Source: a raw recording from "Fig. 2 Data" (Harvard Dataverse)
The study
The project concerns the maturation time of fluorescent proteins in living cells. In this time-lapse experiment (2014-02-16), three bacterial strains (E. coli, inferred) share one agarose microfluidic chip: mut1 and mut2 (inferred GFPmut1 and GFPmut2) and MG (inferred MG1655 parent without GFP).

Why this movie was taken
It is one of 20 track crops from 5 fields, here MG in track 5 of field 4, inferred to be an autofluorescence control. The track is 100 µm long and 1.2 µm deep, with flow gutters at its ends (layout inferred). Medium is M9-based, logged temperature 34.5 (°C inferred), 40x objective. Top panel: phase contrast, cells dark. Bottom: the same place and time in the GFP channel, brighter meaning more signal, autofluorescence included. There are 195 frames, one every 3 min (unit inferred), 0 to 582 min; scale 0.099 µm per pixel (unit inferred) after 1.6x enlargement. No stimulus or medium switch is recorded. Fluorescence was smoothed and off-track background subtracted frame by frame; uneven glow can remain. Contrast is fixed and shared by all movies; bleaching is not corrected. Loose cells outside the track may be another strain.

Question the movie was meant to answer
How do these cells occupy the track over time, and what signal, if any, do they give in the GFP channel?

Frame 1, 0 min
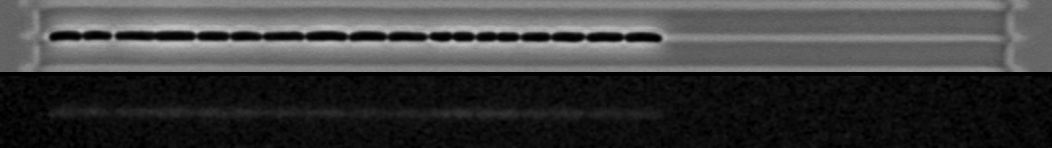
The cells are rod-shaped bacteria, probably E. coli MG1655 without a GFP gene, growing single file in a groove about one cell wide. Each rod normally elongates by inserting new wall along its sides, then divides at midcell, and medium reaches it through the agarose and from the gutters at the track ends. In such a channel growth becomes motion: every cell pushes its neighbours lengthwise, so the displacements add up toward an open end, where surplus cells can be shed into the flow. The sister strains would report how fast new GFP folds and forms its chromophore. These cells probably set the baseline that must be subtracted, the glow of native molecules, chiefly flavins in other work on E. coli (PMC6092379).

At present about 18 cells form an unbroken file of roughly 60 µm, reaching almost to one end, while the remaining third of the track is empty. Individuals span about 2 to 4 µm, and several short neighbours lie in matched pairs, as expected of an unsynchronised population with some recent divisions. The GFP channel shows only a very faint band that stops where the file stops, so the weak signal belongs to the cells and fits autofluorescence. It is not uniform: a few neighbouring cells near the middle are up to nearly twice as bright as the dimmest. Growth cannot be judged from one frame; if they are growing, the file should extend into the empty stretch.

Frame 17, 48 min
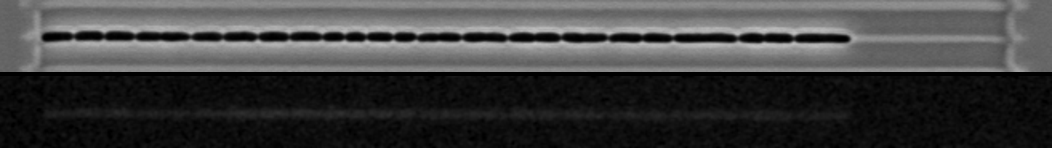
The cells are growing and dividing, and their combined elongation pushes the file both ways: into the empty track, and out over the nearer end, which is therefore open. The leading cell has advanced about 18 µm, speeding up from roughly 0.3 to 0.45 µm/min, as expected when a lengthening file has more growing wall behind its tip. Meanwhile cells pushed past the near end at 9, 24 and 39 min were gone by 15, 33 and 48 min, probably carried off by gutter flow. The net lengthening to about 80 µm therefore understates growth: cells that stay in the file move apart by about 6.5 to 7% every 3 min, a doubling time near 32 min from the very start.

Division keeps pace: the cell second from the tip, smooth at 39 min, is pinched at its middle by 48 min, probably by its septum. The faint GFP-channel band lengthens with the file and weakens by only about 10%, which fits autofluorescence renewed as cells grow. Its brighter patches move along with particular cells, so cells differ slightly in glow.

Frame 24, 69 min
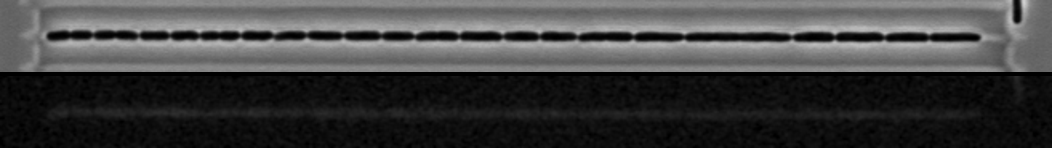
Growth now has the file about 3 µm from the far opening: its tip advanced some 13 µm, accelerating from about 0.5 to 0.7 µm/min. Elongation pushes cells in opposite directions from a nearly stationary point about two-thirds of the way along the file, and near-end cells keep disappearing after reaching the exit, so the visible file lengthens only to about 92 µm.

Following the same cells shows that the leading group lengthens by about 65% in 21 min, a doubling time near 30 min.

The tip cell, about 7 µm long at 60 min, constricts at midcell by 63 min and is clearly two cells by 66 min. A cell behind this group has instead grown from about 6 to 10 µm without a clear constriction, so its division is probably delayed, although its elongation is not.

The GFP-channel band remains faint as the file extends, still consistent with autofluorescence. A rod in the far gutter from 60 min glows no more than the file, so nothing marks it as a GFP strain.

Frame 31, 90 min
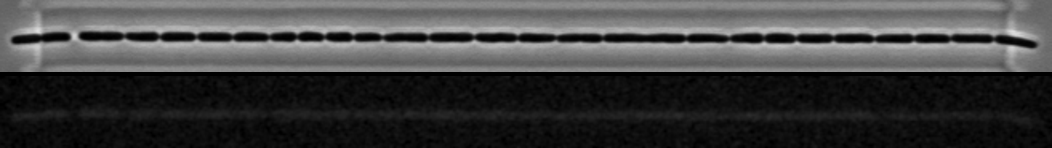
Growth now fills the track from end to end and pushes cells out of both openings, so a span near 101 µm no longer measures growth. The far tip nearly stalls from 78 to 84 min, when the gutter rod reaches the opening. The two cells behind the tip still lengthen from about 5.8 to 6.8 µm, while the whole file slides the other way. Once the rod has gone, by 87 min, the tip advances again and bends into the gutter. The rod, or perhaps pressure at the mouth, probably blocked that exit without slowing growth, whose output left by the near end.

The overlong cell, about 13 µm by 78 min, has resumed division: a septum appears near one quarter point from 75 min and another near the opposite one by 84 min, leaving a longer middle cell between two short ones. It had probably already segregated several chromosomes; in FtsZ-starved E. coli filaments, idle septation sites stay usable and become active again when division resumes (PMC5061873).

The GFP-channel band shows no gain, still fitting autofluorescence, and the gutter rod is equally faint.

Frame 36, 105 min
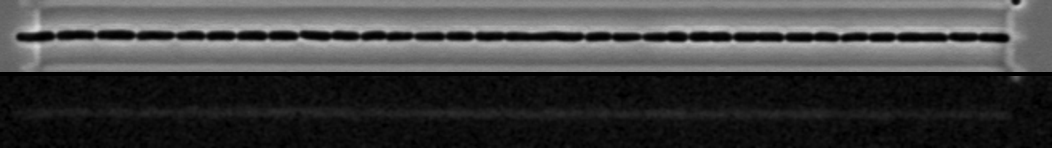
Growth now leaves almost entirely by the near end. After the bent tip cell is lost by 93 min, the new far-end cell reaches the opening by 96 min and stays there, although it lengthens from about 4.1 to 5.6 µm between 93 and 105 min and divides at midcell. The file instead slides the other way, its near-end cells moving from roughly 1.5 to nearly 1.9 µm/min and seven being lost there, which fits a doubling time of 30 to 34 min. A gutter rod touches the mouth only at 99 min, so my earlier claim that such a rod blocks the exit is weakened; friction or adhesion at the mouth is possible.

The overlong cell's two short end products each divide again by 105 min. Its middle product passes 10 µm by 105 min with no constriction at midcell; only near one end is a notch deepening, so division is still lagging in that segment.

The file keeps its faint autofluorescence-like band, whereas a gutter cell shines clearly brighter, probably a GFP-strain cell. The file's dimness is therefore not a failure of GFP detection.

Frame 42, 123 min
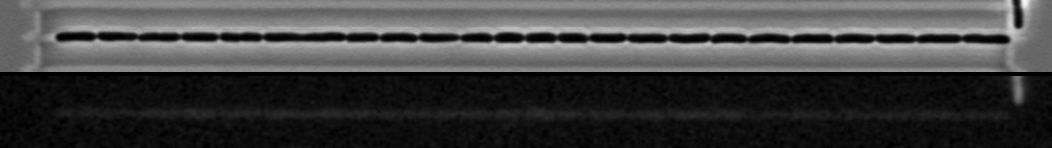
Growth has settled into a steady outflow: with the far-end cell still held at its opening, all new length leaves by the near end at about 1.7 to 2.0 µm/min, and roughly ten cells are lost there. The earlier acceleration has ended because the track now caps how much growing file can push.

The sixteen or so cells on the far side of the overlong segment lengthen from about 42 to 62 µm, doubling in 32 min, yet none clearly divides. Many were newborn at 105 min, so these neighbours, probably close kin, share similar division timing. Cells lengthen while numbers in the track fall to about 23.

The overlong segment cuts off a short cell at each end, one by 108 min and the other between 117 and 123 min. The remaining middle, about 8 µm long at 123 min, has only a slight waist: this line keeps releasing near-normal cells from its ends while its centre stays undivided.

Gutter rods cross the mouth only from 117 to 120 min, so they cannot explain the stall. One is dim, whereas that at 123 min far outshines the file, whose autofluorescence-like glow stays unchanged.

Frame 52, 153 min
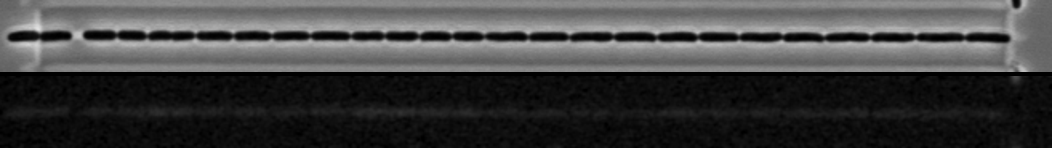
The file's next round of division arrives nearly together, as expected if these cells are close kin that share their cycle timing. Most cells in its far half are undivided or just constricting at 129 min, but by 138 min almost all have halved, raising the total from about 23 to 30. The far-end cell divides by 132 min, roughly 27 min after its previous division. Division changes cell number, not growth rate: the ten far-end cells then lengthen by about 23% from 144 to 153 min, again doubling in about 30 min, while shedding lowers the count.

The overlong cell grows from about 8 to 10 µm by 132 min with only shallow notches, and by 138 min is bending out of the near end. It is gone by 144 min, so the line with delayed division has been flushed out by its neighbours' growth. At 153 min two departing cells have separated from the file, probably drawn off by gutter flow.

The file keeps its faint autofluorescence-like glow, while brighter gutter cells linger beside the far mouth until 147 min.

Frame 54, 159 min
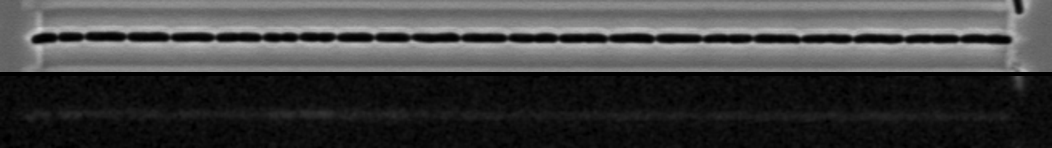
The file keeps growing at its steady pace, converting new wall into outflow through the near end. Counting only the cells present throughout, from the sixth remaining cell to the far opening, the row lengthens from about 85 to 97 µm in 6 min, which again gives a doubling time near 32 min and pushes its near end at 1.7 to 2.0 µm/min. With the far-end cell still held at its mouth, this stretch cannot expand the other way.

Shedding outpaces division for now: four cells leave and only one clearly divides, a pinched cell near the exit that is two daughters by 156 min. Three of the four go by 156 min, including one that was still wholly inside the track, leaving a 2 µm gap that growth refills by 159 min. Gutter flow therefore probably plucks a cell once it begins to emerge.

Some far-half cells, now 4.5 to 5.4 µm, show slight midcell waists, perhaps early septa of the next round. The average glow stays at the autofluorescence-like level, but a short stretch of the near half is nearly twice as bright as the file average and slides toward the exit with its cells, as cell-borne signal should. Its cause is unknown; cells may differ in flavin content or in focus.

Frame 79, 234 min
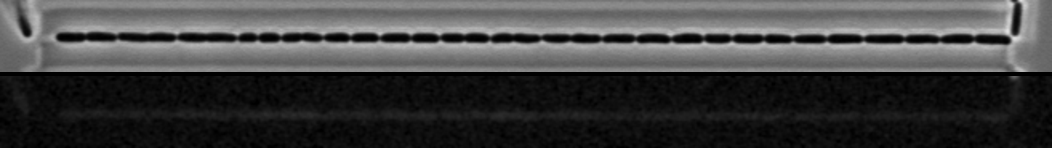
The file keeps renewing itself through waves of division, with growth flushing out the surplus. Count swings as divisions cluster: about 22 cells at 159 min become some 30 by 171, fall to 21 to 23 long cells by 183 to 189 as growth pushes kin out, pass 30 again by 198, drop to about 22 by 219, and recover to 30 by 234. With the earlier round near 135 min, these waves come every 30 to 35 min, about one doubling time. Between 171 and 183 min the nine far-end cells lengthen from about 30 to 38 µm, doubling in about 34 min, close to the established pace.

Synchrony is now loosening: the latest rise is slower than the two before, and at 222 and 234 min long or constricting cells of 4.5 to 6 µm coexist with newborns near 2 µm, probably because small differences in cycle time accumulate.

The far exit is not permanently held. From about 190 min the end of the file slides outward, a cell protrudes nearly 3 µm by 198, and it is gone by 204; the new end cell is then held at the mouth again. Gaps at the near end at 210 and 234 min fit cells being carried off.

The autofluorescence-like glow stays flat through these divisions, about a quarter below its starting level, while some gutter cells shine brighter.

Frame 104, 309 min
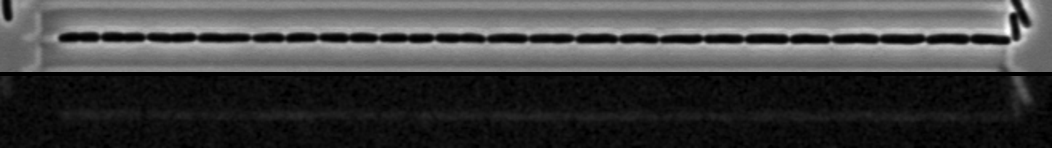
Growth keeps replacing the file from its far end, where division remains closely timed. Between 258 and 270 min the two far-end cells become four. Between 285 and 297 min the last five, then about 4.5 to 5.5 µm long, become ten, so rounds there come about 27 min apart. Loss of synchrony is thus less general than I suggested at 234 min: close kin still divide together, while cells elsewhere are more mixed.

From 297 to 309 min the nine far-end cells lengthen from about 30 to 39 µm without clear division, doubling in about 33 min. At that pace, nearly the whole present file probably descends from the five or six far-end cells at 234 min, which would keep relatedness high. Older lineages leave by the near end, where cells protrude at 258, 270 and 297 min and are gone by 285 and 309.

The far-end cell stays put with gutter rods present or absent, further weakening the blocking idea. The file's autofluorescence-like glow is flat; at 309 min one neighbouring gutter rod is clearly brighter, the other dim.

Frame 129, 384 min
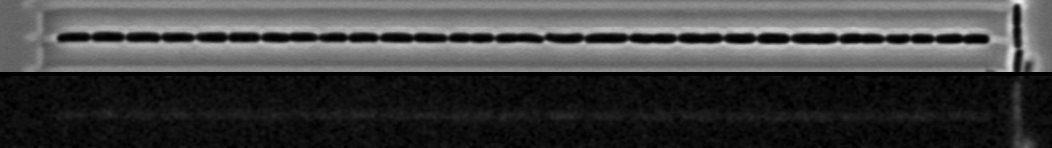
The far end now changes owners: its cells are lost to the gutter one after another, and their inner neighbours take over the position. The end cell, held at its mouth until 327 min, divides; the outer daughter projects about 1 µm at 330 and is gone by 333, leaving its sister about 1 µm inside an unobstructed mouth. The cells behind keep moving outward meanwhile, so loss of the end cell, not a slide of the file, uncovers the mouth. Other end cells go by 357 and 366 min. The hold at this mouth has therefore ended, and a file renewed from a fixed far-end cell was only a temporary state.

From 321 to 348 min six cells just behind the end lengthen together from about 17 to 28 µm, doubling in about 37 min, a little slower than before. These kin remain loosely synchronous: most cells constricted at 348 min have split by 360. The cell second from the end is about 6.5 µm at 357 min and does not split. It becomes the tip by 366, reaches about 9 µm by 372 and more than 10 µm by 378, projecting into the gutter, and is gone by 384: a second line whose elongation outran division. The two cells behind it each divide, and the new end advances about 5 µm, leaving a 2 µm gap.

The autofluorescence-like glow is unchanged beside brighter gutter rods.

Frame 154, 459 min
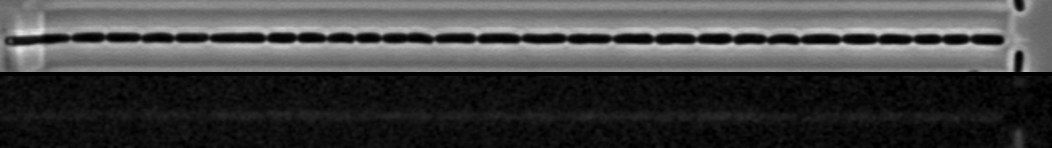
Growth still doubles cell length in about 33 min, but its surplus now leaves by both openings. At the far mouth loss is quick: growth nearly refills the 2 µm gap by 387 to 390 min, then end cells vanish by 393 and again by 399, each time reopening a gap. The four cells behind them lengthen together from about 10 to 16 µm between 384 and 408 min without clearly dividing, and they bring a new tip out of the mouth at 408. At 420 min both ends lie inside the track again, so cells have probably been shed at each. At 435 min another far tip bends into the gutter, probably dragged by flow or crowded by neighbouring rods, and is gone by 447. At 459 min the near end projects about 3 µm.

Growth now pushes outward from a point about three-quarters of the way to the far mouth, so cells well inside the file have become the lasting source.

Far-end kin still divide nearly together: short at 384 min, they are 3.5 to 4 µm long at 408, short again by 420, and mostly about 2 µm by 447. Turnover at this end therefore has not erased their shared timing.

The autofluorescence-like glow remains flat. Gutter rods range from bright to dim, as expected if different strains pass through.

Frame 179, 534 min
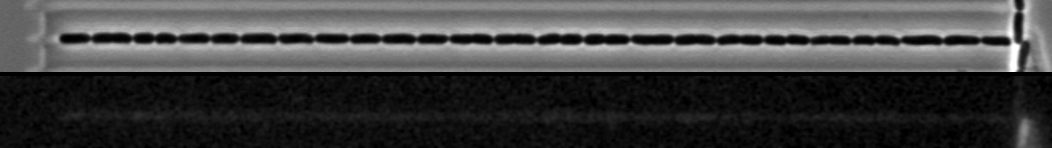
The file is still in steady exponential growth after almost nine hours, so the medium evidently still feeds cells along the whole track. From 498 to 510 min a six-cell stretch on the far side lengthens from about 18 to 24 µm, doubling in roughly 32 min, much as it did in the first hours.

Which exit takes the surplus keeps changing. The far tip projects about 2 µm across the gutter at 498 min, and by 510 about 9 µm of the file beyond that stretch is gone. Near-end loss continues too: at 483 min the outermost cell has separated, and at 534 the file ends about 2 µm inside the near mouth, probably after flow carried cells off. Cells near the far end are short at 498 min, about 3.5 µm at 510 and mostly short again by 522, so close kin probably still divide loosely together.

The cell projecting at 498 min stays as faint as the file beside a brighter gutter rod, so confinement in the track does not explain the dimness; weak autofluorescence still fits.

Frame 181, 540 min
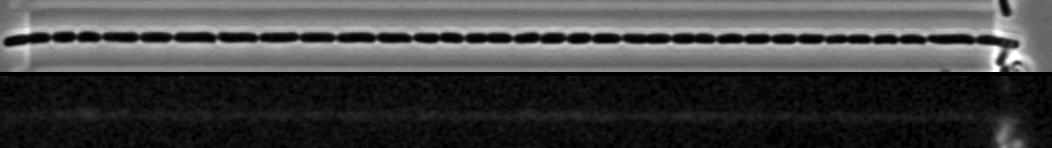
The file is feeding both exits almost equally, because growth now pushes outward from a still point near its middle. By 537 min it has lost one cell at each end, so its span stays near 94 µm and hides the growth. The cells that remain lengthen together from about 88 to 100 µm in 6 min, doubling in 31 min. From 537 to 540 min, with no visible loss, the near end moves out at about 1.2 µm/min and the far end at 0.9, measured against the track mouths. Each tip ends about 2 µm outside, bent, probably by flow or, at the far mouth, by contact with gutter rods.

The near-end cell, waisted at 537 min, is kinked at that waist by 540, so it has probably just divided. Cells in the middle are mostly near 2.3 µm, many in newborn-like pairs, whereas a nearer block is undivided at 3 to 4 µm, again suggesting that division timing is shared locally.

The emerging far tip stays faint near a brighter gutter rod, still fitting autofluorescence.

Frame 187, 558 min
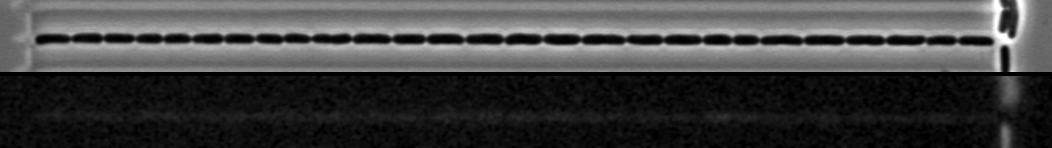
Division sweeps through one group of neighbours while growth keeps feeding both exits. The six-cell block that was undivided at 540 min splits almost together: two cells have halved by 549 min and the other four by 552. Cells farther along that were newborn-sized at 540 have grown from about 2.3 to 3.4 µm, and most remain undivided. This supports the idea that close kin share division timing and that adjoining lineages are out of phase.

Between losses, the remaining row lengthens by about 7% every 3 min, still doubling in about 30 min. Outflow is less even than at 540: the near end usually carries more, about 1.1 to 1.5 µm/min against 0.4 to 0.9 at the far end, and roughly nine cells leave there versus four. Each far cell goes soon after reaching the mouth, probably carried off by flow; the loss by 546 leaves a 2 µm gap that growth refills by 549.

The file stays autofluorescence-like. Two neighbouring cells toward the far side are up to about twice as bright as the rest. The extra signal stays with them as they drift outward, and the background beside them is not raised, so it belongs to those cells, though it is still far below the bright gutter rods.

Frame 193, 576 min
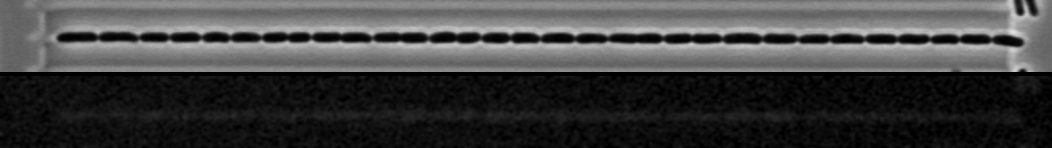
Growth holds its exponential pace and, with division, replaces about a third of the file in 18 min. Cells present throughout each 3 min step after 570 min lengthen by about 7%, again doubling in roughly 30 min. They push apart from a nearly still pair about 70% of the way toward the far mouth, so the longer near-side stretch sheds about seven cells and the far side three. A still point so off-centre probably means greater resistance on the far side.

At 561 and 567 min the far-end cell is gone although it was last seen just inside its mouth; it probably emerged and was carried off between frames. At 570 min the tip touches a gutter rod, yet by 573 that cell has also gone, so contact does not block exit.

The four far-side neighbours, about 3.5 to 3.8 µm at 558 min, become eight by 570, completing their delayed local round. Births thus outpace losses, from 27 to about 31 cells. The autofluorescence-like glow shows no division-linked change.

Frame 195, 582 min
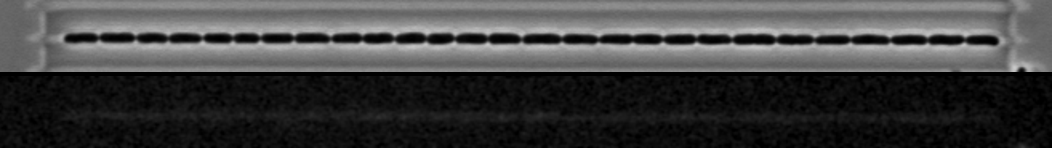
The file is between division rounds: every cell is elongating but none clearly divides, so growth now only lengthens cells and expels kin. The 27 cells present throughout lengthen together from about 81 to 93 µm in 6 min, doubling in roughly 31 min, while four losses reduce the count from 31 to 27. Many of these cells were born between 549 and 570 min, so their next divisions are probably only now coming due.

Pushing still radiates from a nearly fixed cell junction, now about 64% of the way to the far mouth, at roughly 1.2 µm/min toward the near end and 0.6 toward the far. Two cells go at each end, and both tips retreat inside. One lost near-end cell was last seen about 1.6 µm inside its mouth, so removal closely follows emergence.

After 582 min the file still grows exponentially, and its GFP-channel signal remains a faint band, fitting autofluorescence rather than accumulating GFP.

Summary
These rods elongate exponentially in a single-file track, so each cell's growth pushes its neighbours lengthwise and becomes outflow once the track is full. At 0 min, about 18 cells left a third of the track empty. They advanced into it with increasing speed, came within 3 µm of the far mouth by 69 min and filled the track by 90 min. Length doubled in about 30 to 35 min from the first frames until 582 min, while division and shedding held most counts between 22 and 31. Expelled cells vanished soon after emerging, probably carried off by gutter flow.

Surplus left almost entirely by the near end from about 93 to 327 min, apart from a brief release at the far mouth near 190 to 204 min, and then by both ends. Two lines divided late: one overlong cell from about 70 min, whose last long product was flushed out by 144 min, and another that left by the far mouth by 384 min. Division came in waves about 30 to 35 min apart, persisting later as rounds within neighbouring groups.

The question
The movie answers occupancy clearly. The file is partial at 0 min, essentially spans the track by 90 and 105 min, and remains in steady turnover at 234, 534 and 582 min, with only brief gaps where end cells were lost.

It answers the signal question well for level, only partly for source. The cells give a very faint band that stops where the file stops, about 7 counts above background at first. It sinks by about a quarter in the first three hours, then stays near 5 to 5.5 without any rise. The GFPmut2 strain in the same field is about seven times brighter and fades by a similar fraction over that time, so bleaching, focus or a shared change in physiology could explain the early decline. The other two no-GFP tracks examined give a similar 6 to 9 counts, and bright gutter rods show that GFP-level signal was detectable. This fits GFP-free autofluorescence, although strain identity is inferred and the molecule behind the glow is not shown. Cells also differ up to about twofold, and the differences travel with them.

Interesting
First, neighbouring cells divide nearly together, as at 129 to 138 and 540 to 552 min. Kin may inherit similar size and cycle stage, and outflow keeps the file closely related; in another E. coli study, sister cells' cycle times stayed correlated for several generations (PMC7932692). I am fairly sure of the clustering, less of the cause. Full lineage tracking could compare sisters and cousins with unrelated neighbours at equal distances.

Second, the point from which growth pushes outward moves: about 55 to 65% of the way to the far mouth while the file advanced, at the far mouth from about 96 to 327 min, near three-quarters around 400 min, and near mid-track at 540 min. Unequal, changing resistance along the walls or at the mouths is probable, but flow and cell loss could contribute; gutter rods alone do not explain it. Velocity profiles under altered track width, coating and gutter flow would test this.

Third, overlong cells kept elongating while division lagged; the first then cut off short cells from its ends. Delayed septation with continued chromosome segregation is plausible but unproven. Nucleoid, FtsZ and SOS reporters could separate a division fault from DNA damage.

